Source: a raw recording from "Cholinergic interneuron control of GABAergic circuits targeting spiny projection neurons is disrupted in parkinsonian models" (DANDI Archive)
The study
The authors ask how cholinergic interneurons, which release acetylcholine, act on GABAergic interneurons that regulate spiny projection neurons, comparing control and Parkinson's-model mice in brain slices.

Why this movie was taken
It is one of many repeated trials made to compare electrically evoked acetylcholine release between groups. This is mouse 1 of the Parkinson's-model group (male, C57BL/6; keyword "dopamine depletion", exact model not stated), slice 4, field 3, trial 1. A 280 µm sagittal slice of striatum is imaged by two-photon microscopy (920 nm) with GRAB-ACh3.0, a membrane sensor that brightens on binding extracellular acetylcholine. Left: fluorescence, fixed contrast. Right: dF/F against the 3 s before the pulse, black -20% to white +150%. The field is a disc 50 µm across; corners and central dot are unscanned. 232 frames, about 51 ms apart, 0 to 11.87 s. One electrical pulse is logged at 4.95 s, from a bipolar electrode outside the field. Frames are smoothed over three frames and in space, more on the right; fine flicker is photon noise. Motion and bleaching are uncorrected. Any drug present in this trial is not stated.

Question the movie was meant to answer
Does the sensor signal change around the single pulse, and if so when, where, by how much and for how long?

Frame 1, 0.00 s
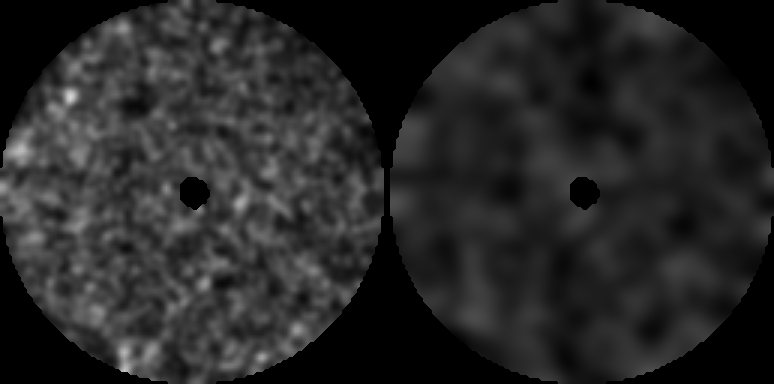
The striatal neuropil here is at rest, about five seconds before the pulse, with extracellular acetylcholine near its baseline. In striatum generally, cholinergic interneurons are only 1-2% of neurons, but their dense axons reach almost everywhere. Many fire spontaneously in slices, and acetylcholinesterase clears what they release within milliseconds, so ambient acetylcholine reflects a balance between the two. The transmitter acts on nicotinic receptors, including those on some GABAergic interneurons, and on muscarinic receptors, including autoreceptors that restrain further release.

GRAB-ACh3.0, built on a muscarinic M3 receptor, reports acetylcholine reaching the membranes that carry it; which cells express it here is not stated. Sensor-bearing membrane fills the field as a fine mesh, probably dendrites, axons and other thin processes. A few small dim gaps may be cell bodies or vessels, though noise could produce some of them. The dF/F map stays close to zero, its soft patches being no more than photon noise would give, so no local release stands out. This does not mean acetylcholine is absent, because a steady tone would be hidden in the baseline.

The pulse should excite cholinergic axons directly, and perhaps other fibres, testing how much acetylcholine this dopamine-depleted tissue can release and how quickly it clears.

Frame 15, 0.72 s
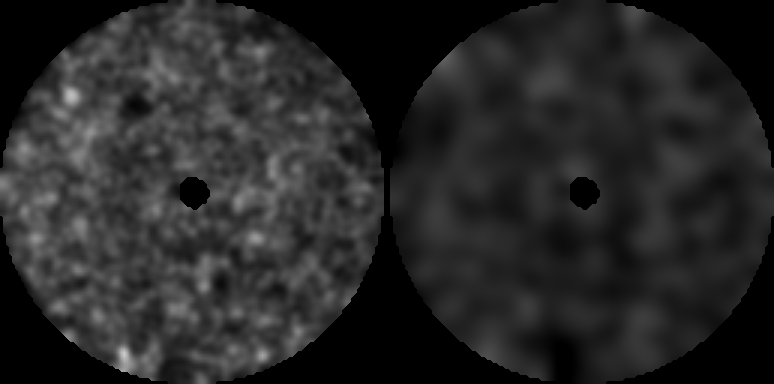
Acetylcholine release and clearance still appear balanced: the GRAB-ACh3.0 signal shows no sustained rise or fall over these 0.7 s, and its faint patches change place from one moment to the next. In other preparations this sensor takes some hundreds of milliseconds or longer to dim after acetylcholine leaves, so a sizeable release across the field should have outlasted several frames. None did. Cholinergic interneurons may still be firing, since unsynchronised release from many intermingled axons would blend into a steady tone, and small local events could be lost in the noise.

The neuropil's fixed structure is clearer. The most distinct dim gap and a second, fainter one keep their places, so they are probably real sensor-poor structures and not noise. At roughly 3-4 µm across they are small for neuronal cell bodies; a capillary, an unlabelled process or a small axon bundle would fit better.

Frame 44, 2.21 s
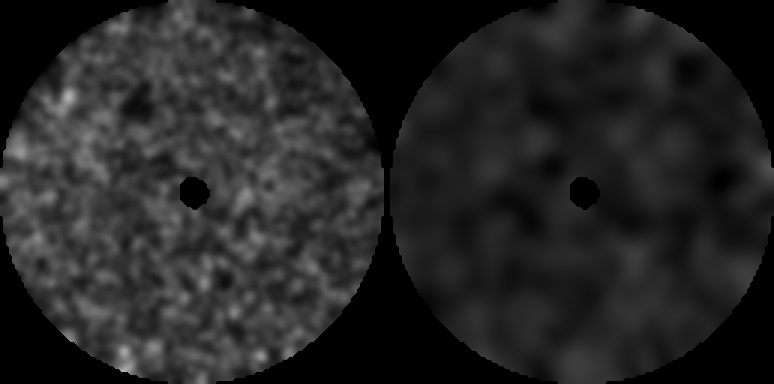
The striatal neuropil stays at rest, with no sudden rise in GRAB-ACh3.0 signal across the field. Faint local patches come and go within about a quarter of a second and do not spread or recur in one place, so they are no better evidence of spontaneous release than photon noise.

The signal does sink slowly. It sat about 4% above the reference at 0.7 s and is about 1% above it by 2.2 s, a loss of roughly 1.7% per second across the whole field. The dF/F reference covers roughly 1.95 to 4.95 s, so this early excess is informative. Gradual bleaching of the sensor is the likeliest reason, because the same early decline appears in control trials of this study; a slow fall in acetylcholine tone is possible but nothing here requires it. The clearest sensor-poor gap and a persistent sensor-rich spot hold their positions, so the tissue is steady enough for a later field-wide rise to be read as added acetylcholine and not movement.

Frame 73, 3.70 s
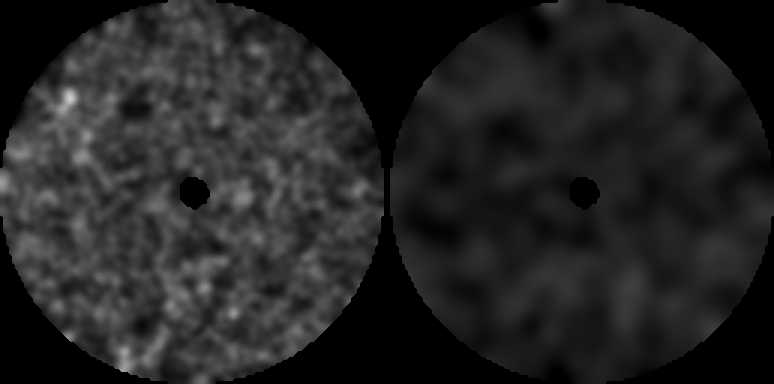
Acetylcholine in the striatal neuropil still shows no detectable event, and this window lies entirely before the pulse. The GRAB-ACh3.0 map averages near zero partly by construction, since these frames belong to the dF/F reference. The more useful evidence is that no brief field-wide rise stands out within it: the field average only eases down by about 1% per second, continuing the slow loss seen earlier, as bleaching would. Weak patches at the field's edge and around the centre shift place between moments and do not persist, as photon noise would.

Cholinergic axons crossing this 50 µm field therefore show no sign of a large synchronous spontaneous discharge over these 1.5 s. Sparse or unsynchronised firing remains possible, as does a silent local network; the sensor cannot separate them here. The main sensor-poor gap and the sensor-rich spot near it keep their positions, so the same membrane is still being sampled as the pulse approaches.

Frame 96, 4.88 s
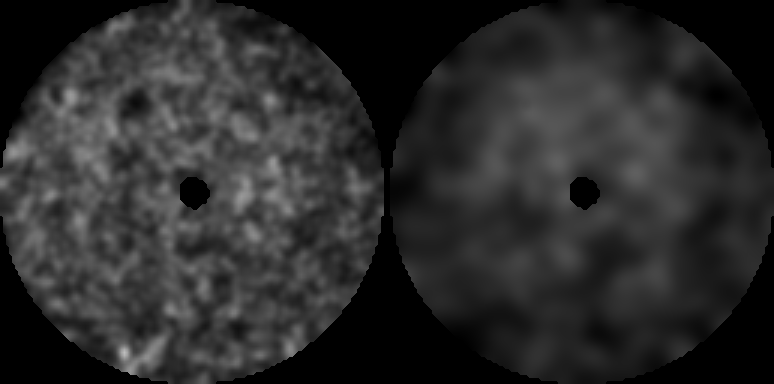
Acetylcholine is now rising in the striatal neuropil: GRAB-ACh3.0 stays near baseline through 4.68 s, then by 4.88 s brightens by roughly 20% across the inner two thirds of the field, and by 20-35% in one half of that area, while the rim stays near zero. Unlike the earlier flicker, the change spans tens of micrometres, as expected if many intermingled cholinergic axons release together and the transmitter reaches membranes throughout the mesh. The tissue has shifted by only about 0.1 µm, too little to cause it.

The rise appears about 70 ms before the logged pulse, but three-frame smoothing mixes in the next frame, which straddles it. This is therefore most likely the leading edge of the evoked response, diluted by pre-pulse signal. The boundary is roughly circular, about 15-17 µm from the centre, as expected if each frame is scanned in a spiral from the rim inward and the pulse came part-way through: the rim was sampled just before it and the centre just after. Other trials of this study, a control included, show the same inner-first onset in the same frame, so a spontaneous discharge is unlikely. The ring does not map release sites.

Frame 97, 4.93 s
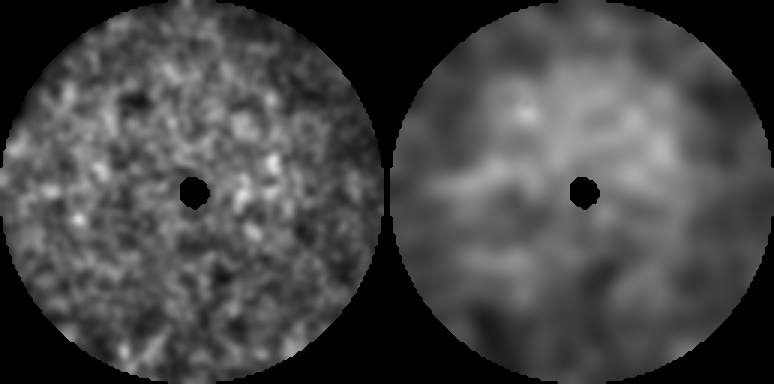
Acetylcholine is flooding the neuropil: within one frame, GRAB-ACh3.0 climbs from about 25-30% to roughly 70-90% above baseline over much of the stronger half around the centre, and to about 30-60% in the weaker half. Three-frame averaging blunts the onset, so the true rise is steeper. A near-simultaneous volley of vesicle release from many cholinergic axons would explain this speed and breadth. Release itself may already be over, since the sensor takes tens of milliseconds or more to respond fully.

The rim, near zero a frame ago, has now risen to roughly 20-30%, as expected if it was sampled before the pulse in the first averaged frame. This strengthens the reading of an evoked response. Scan order alone would not make one half brighter than the other; uneven axon density, recruitment or background light could.

The tissue also moves: its fixed structures are displaced by about 0.4 µm. So small a shift changes the field's average brightness by less than 1%, so it cannot explain the rise, but it can distort micrometre-scale detail. The hottest spot, near 110%, lies at the edge of the main sensor-poor gap, where brighter membrane sliding over a dim baseline inflates dF/F, so it is not good evidence of a release site.

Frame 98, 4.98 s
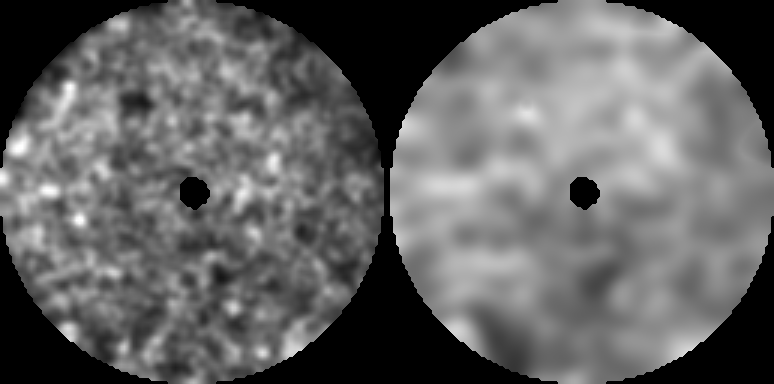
Acetylcholine's effect now covers nearly the whole field. GRAB-ACh3.0 along much of the rim has jumped from roughly 20-30% to 60-85% above baseline, with patches of 100% or more, while membrane around the centre rises more modestly, from about 50-75% to 60-90%. The rim catches up on nearly all sides within one frame because, with scanning from the rim inward, the frame after the pulse is the first to sample it with acetylcholine present. That fits near-simultaneous release from axons throughout the neuropil. Acetylcholine spreading outward from the centre is less likely: diffusion would cover only about 10 µm in 50 ms, and acetylcholinesterase would cut that further.

The response remains uneven. A small area near one edge and another beside the centre lag well behind. Neither is dim at rest, and the one near the edge is about twice as bright as average, so missing sensor is not the reason; fewer cholinergic axons, or fluorescence that does not respond to acetylcholine, would fit. The tissue is now displaced by about 0.6 µm, its largest shift so far, so the brightest spot, beside the main sensor-poor gap, is partly a product of that movement.

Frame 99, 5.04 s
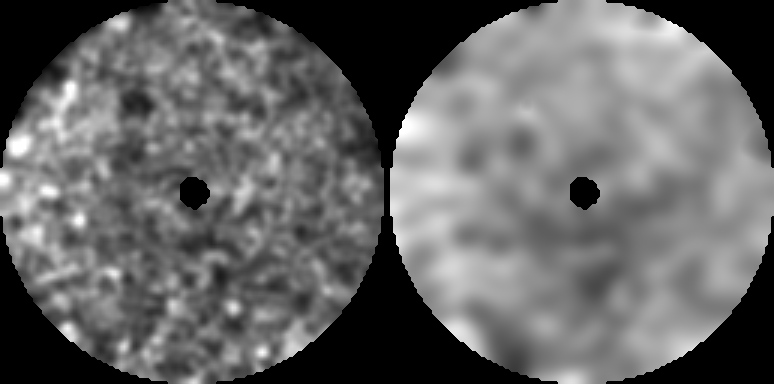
Acetylcholine release has probably ended, and the neuropil seems to be at the peak of its response, about 80% above baseline averaged over the field. GRAB-ACh3.0 still climbs along parts of the rim, reaching roughly 100-140% on one flank, while much of the membrane around the centre slips from about 60-90% to 50-70%. If each frame is scanned from the rim inward, the centre already responded in the frame that straddled the pulse and the rim only in the next, so the averaged signal peaks later at the rim without any second release.

The central dip may be the start of clearance by acetylcholinesterase, with sensor unbinding following. It is early for a sensor that usually dims over hundreds of milliseconds, so noise may contribute.

The brightest spot, over the main sensor-poor gap, has faded, with a dim patch now beside it; the nearby band persists, less strongly. The lagging areas below the centre and at one edge remain low. The tissue is still displaced by a little over half a micrometre, too little to shape the field-wide signal but enough to sharpen or blur single spots.

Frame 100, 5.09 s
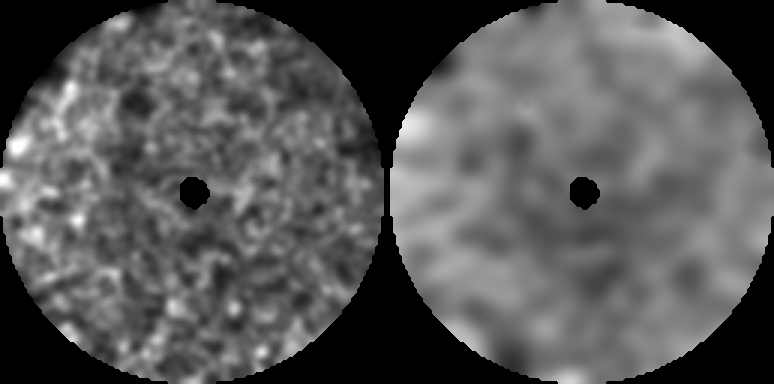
Acetylcholine's effect on the neuropil has passed its peak: GRAB-ACh3.0 is dimming across most of the field. The half that responded more strongly slips from roughly 75-95% to 55-75% above baseline, and membrane around the centre falls to about 35-55%, extending the dip seen there one frame ago. Because consecutive averages share two raw frames, the underlying fall is steeper than it looks. A decline this broad supports clearance over noise as the cause of that earlier dip.

Acetylcholinesterase has probably removed most of the released transmitter already, so the fading now would largely follow acetylcholine leaving the sensor. There is no sign of a second release wave that would sustain the signal.

One flank remains highest, near 80-100% with brighter spots at its edge. Its resting sensor signal is about a fifth brighter than the field average and its absolute rise is larger still, so a dim baseline is not inflating it; more acetylcholine or a greater share of responsive sensor there fits better. A low-response spot persists near the fainter sensor-poor gap, where background light could dilute the response.

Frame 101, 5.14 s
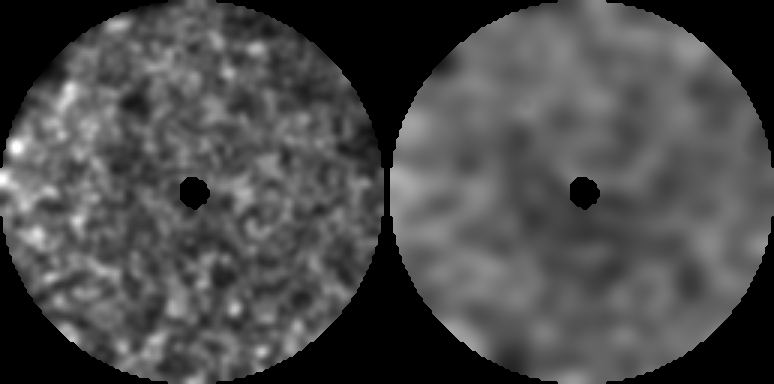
The neuropil is losing its acetylcholine signal everywhere, with no region rising against the trend. GRAB-ACh3.0 falls from about 55-75% to 40-55% above baseline in the stronger half and to roughly 25-45% around the centre; the flank that was highest drops to about 55-80%. Losing about a quarter of the response in 50 ms corresponds to a decay of roughly 200 ms. So prompt a decline suggests that release was brief and that acetylcholinesterase is working: in other striatal slices, a drug that inhibits this enzyme prolonged the same sensor's evoked signal [PMC13449880].

The rim-to-centre difference persists. With scanning from the rim inward, the rim is sampled tens of milliseconds sooner after the pulse than the centre of the same frame, so it has had less time to fade. Matched for time, the two differ by only about a tenth, so most of this difference need not mean uneven release. The brighter flank does exceed the opposite rim, which timing cannot explain. A curved band beside the centre fades less than its surroundings, but shared averaging makes this weak evidence for lingering acetylcholine.

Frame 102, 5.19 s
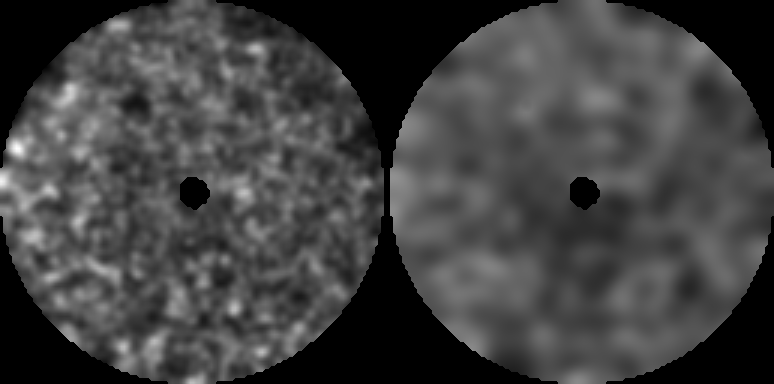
The neuropil keeps shedding its acetylcholine signal about 240 ms after the pulse. GRAB-ACh3.0 falls from about 40-55% to 30-45% above baseline in the stronger half, from 25-45% to 15-35% around the centre, and from 55-80% to roughly 45-60% on the brightest flank.

Strong and weak areas lose a broadly similar fraction, so the flank probably does not clear acetylcholine more slowly at this stage. A larger initial response there fits better. With free acetylcholine probably mostly hydrolysed, sensor unbinding is likely to set much of this pace, so the true transmitter pulse was shorter than the fading suggests.

The curved band beside the centre now blends into its surroundings, further weakening the case for lingering acetylcholine. A spot above the centre and a small patch at the rim brighten slightly, but neither spreads, so noise explains them better than renewed release.

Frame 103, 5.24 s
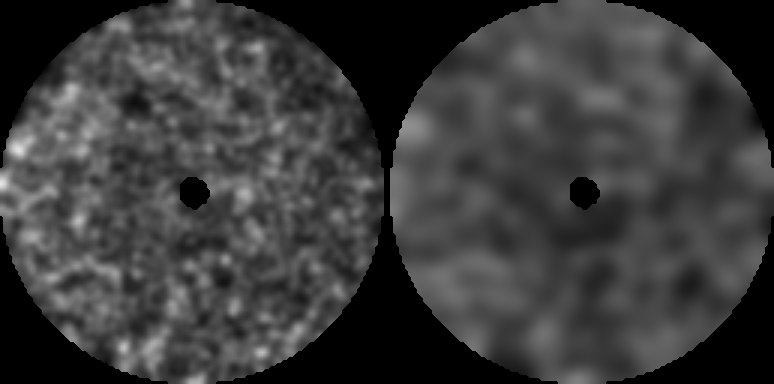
The neuropil continues to return toward rest, about 290 ms after the pulse. GRAB-ACh3.0 slips from about 30-45% to 20-35% above baseline in the stronger half and from 15-35% to roughly 10-25% around the centre, while the strongest flank mostly fades to about 35-50%. Each step now removes less signal than those just after the peak, as expected when the remaining acetylcholine-bound sensor shrinks, so this need not mean acetylcholinesterase is slowing. The centre still carries almost a fifth of its resting brightness above baseline, but it is falling in step with the rest, so no acetylcholine plateau is visible there.

Small patches on opposite rims hold or brighten slightly, but their surroundings do not follow, so noise is likelier than renewed release. A spot overlapping the main sensor-poor gap stays slightly above its neighbours. The tissue is still displaced by nearly half a micrometre, which carries brighter membrane over that dim baseline and exaggerates dF/F, so this is not good evidence that acetylcholine lingers.

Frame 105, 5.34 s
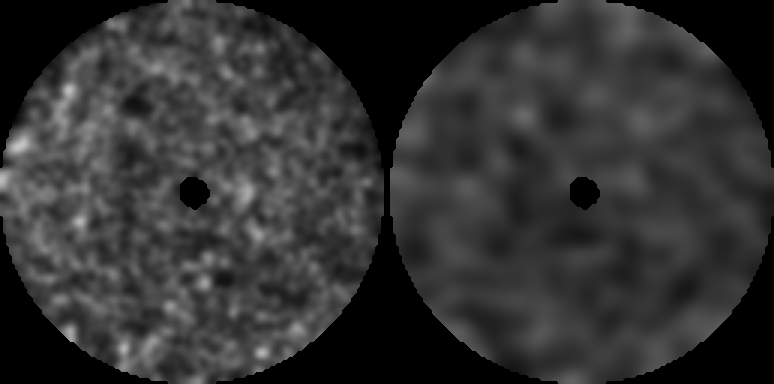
The neuropil has nearly shed its evoked acetylcholine signal about 390 ms after the pulse. GRAB-ACh3.0 falls over these 100 ms from about 20-35% to 10-25% above baseline across most of the field, and around the centre to roughly 10-20%. The flank that responded most drops from about 35-50% to 10-30%, so it now barely stands out. This convergence argues against a local pocket of strong continued release there.

The signal still loses about a fifth to a quarter per frame, much as it did just after the peak, so a single decay of roughly 200 ms describes it well. Sensor unbinding probably sets much of that pace, although slow removal of the last acetylcholine could contribute; the sensor alone cannot separate the two.

Cholinergic axons show no sign of a second synchronous discharge. Patches near or slightly below zero are no larger than the noise, so they do not show that tonic acetylcholine has dipped.

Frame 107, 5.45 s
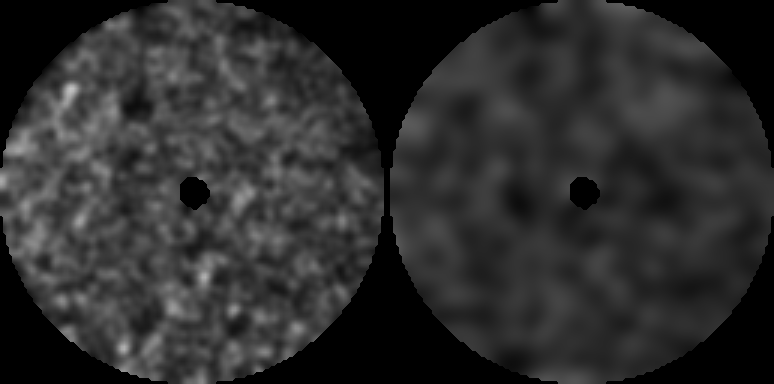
The neuropil is close to its pre-pulse state about half a second after the stimulus. GRAB-ACh3.0 falls over these 100 ms from about 10-25% to roughly 5-17% above baseline across most of the field. The flank that responded most keeps only a small excess, about 5% above the field average. This proportional loss still fits a single decay of roughly 200 ms, with acetylcholine leaving the sensor and no sign of sustained release. Nicotinic receptors on nearby GABAergic interneurons probably experienced a much shorter acetylcholine pulse than this tail implies.

One area several micrometres wide, between the centre and rim, stays near 20-30%, its shape shifting as the surroundings dim. Slow local clearance or a little extra release is possible, but the first and last averages share a raw frame and the patch is only modestly above the noise. The tissue remains displaced by about 0.4 µm and is sliding back slowly. A shift that small changes the field's average brightness by less than 1%, so it does not explain the return toward baseline.

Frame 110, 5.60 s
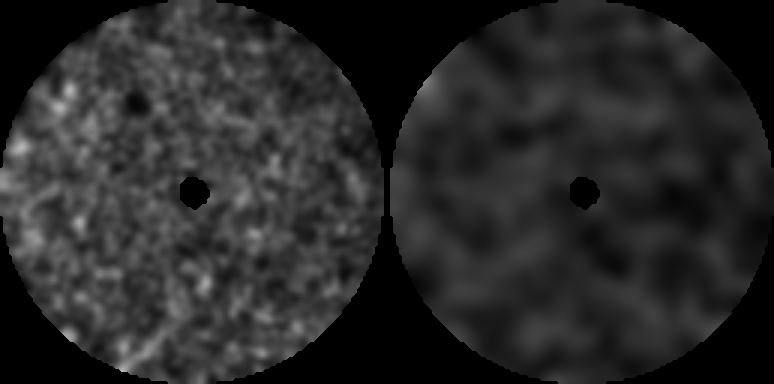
The neuropil has returned almost to rest about 650 ms after the pulse. GRAB-ACh3.0 eases from about 8-15% to roughly 5-10% above baseline across most of the field, with patches near or slightly below zero beside the centre. The fall is now comparable to the noise between frames, so this small remainder still fits the roughly 200 ms decay but cannot rule out a slower, weak tail. The last acetylcholine is probably leaving the sensor, with no sign of a sustained plateau or a second volley.

The area that lingered between the centre and rim loses its distinct shape and fades to about 10-20%. These first and last averages share no raw frames, so its loss weakens the case for slow local clearance or extra release there. A spot on the opposite rim brightens only in the last frame and does not spread, so noise is likelier than renewed release. Slightly negative patches likewise do not show a pause in cholinergic firing.

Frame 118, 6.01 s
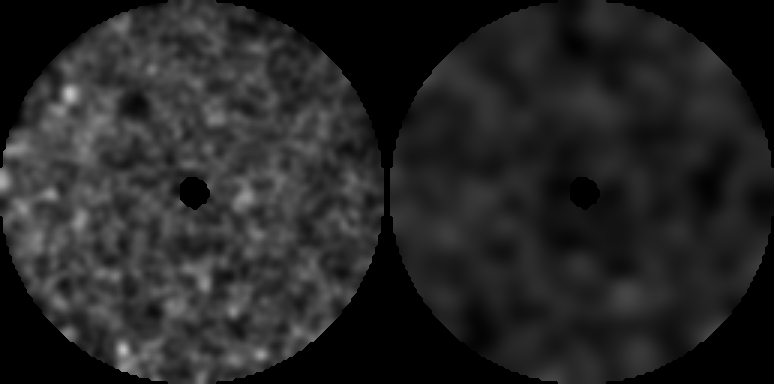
The neuropil is back at rest about a second after the pulse. GRAB-ACh3.0 settles from about 5-10% above baseline to within a few percent of it across most of the field, and the area that lingered between centre and rim no longer stands out. A decay of roughly 200 ms predicts almost nothing left by now, so any slower tail, as expected from persistent release or poor clearance, must be weak. This dopamine-depleted tissue therefore cleared the acetylcholine from this single pulse; whether it did so at a normal rate needs the control trials.

Membrane around the centre now looks slightly below baseline. In other striatal work, cholinergic interneurons can pause after synchronous activation, partly through dopamine D2 receptors, and muscarinic autoreceptors can restrain release. Such a dip in tone is possible, but noise or slight bleaching would look the same. Faint patches above the centre change shape and do not grow, so they are no evidence of renewed release.

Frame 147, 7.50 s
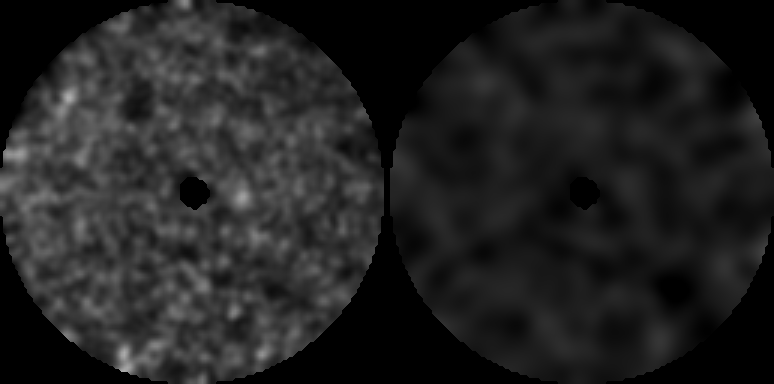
The striatal neuropil stays at rest from about one to two and a half seconds after the pulse, with no second wave of acetylcholine release. GRAB-ACh3.0 remains within a few percent of its pre-pulse level across the field. A patch near one rim reaches perhaps 20-30% above baseline at 6.53 s but is gone a quarter of a second later, as noise would be. With a decay of roughly 200 ms, another volley as large as the evoked one would have left a visible remnant, although small or unsynchronised release could be missed.

The field as a whole is sinking slowly, from about zero at 6.2 s to about 3% below the reference by 7.5 s. The centre sinks with it and stays only 1-2% lower than its surroundings, which is within noise, so it gives no clear sign of a local pause in cholinergic firing. The pace is no faster than the loss before the pulse, so bleaching explains it better than a fall in acetylcholine tone. The tissue has also relaxed: its displacement shrinks from about 0.2 µm to almost nothing by 7.5 s, so the main sensor-poor gap is back in its pre-pulse place.

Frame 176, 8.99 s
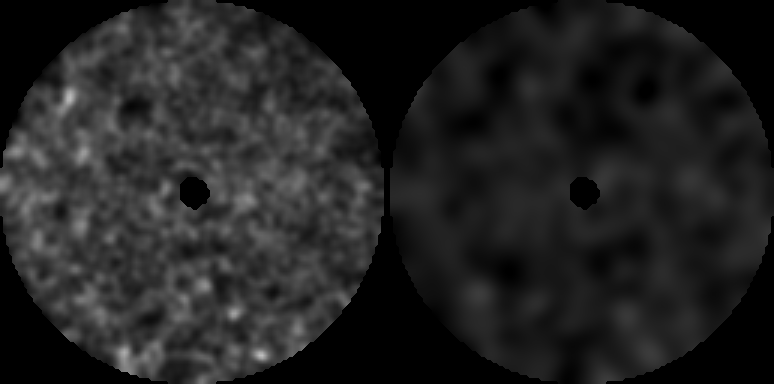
The striatal neuropil remains at rest from about 2.5 to 4 s after the pulse, with no delayed wave of acetylcholine release. GRAB-ACh3.0 averages about 3% below its pre-pulse level across the field. The deficit is slight, has no local focus and grows slowly, continuing the decline already present before the pulse, so bleaching of the sensor is the likeliest cause. A small lasting fall in acetylcholine tone could hide within it, but nothing here points to one, and no abrupt undershoot follows the response.

A weak patch between centre and rim, perhaps 10-20% above baseline, occupies nearly the same place at 8.48 and 8.74 s. Its signal drops to baseline between these moments, and equally strong coincidences occur by chance before the pulse, so it is better read as two flickers of noise than as one lasting release. The main sensor-poor gap holds its place to within about a micrometre.

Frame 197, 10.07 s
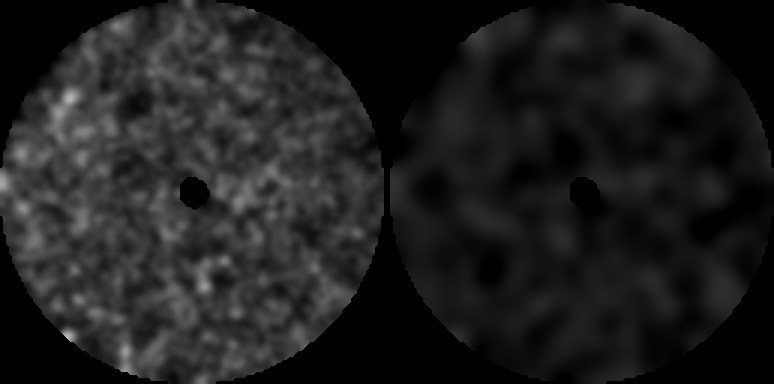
The striatal neuropil remains at rest from about 4 to 5.1 s after the pulse, with no new field-wide release of acetylcholine. GRAB-ACh3.0 averages about 4% below its pre-pulse level, dipping briefly to about 6% below at 10.07 s. The dim patches change place from sample to sample, so they do not mark a region where acetylcholine has fallen. The deficit continues a slow decline that began before the pulse and also runs through control trials of this study, so bleaching is the likeliest cause; a small focal drift or lower cholinergic tone cannot be fully excluded.

A spot near one rim reaches perhaps 20% above baseline at 9.71 s but has faded by 9.87 s without spreading, so noise is likelier than local release. The main sensor-poor gap holds its place to within about a micrometre, though its outline softens at times. The single pulse therefore left no aftereffect on ambient acetylcholine that can be told from this drift, although whether a second pulse would release as much was not tested.

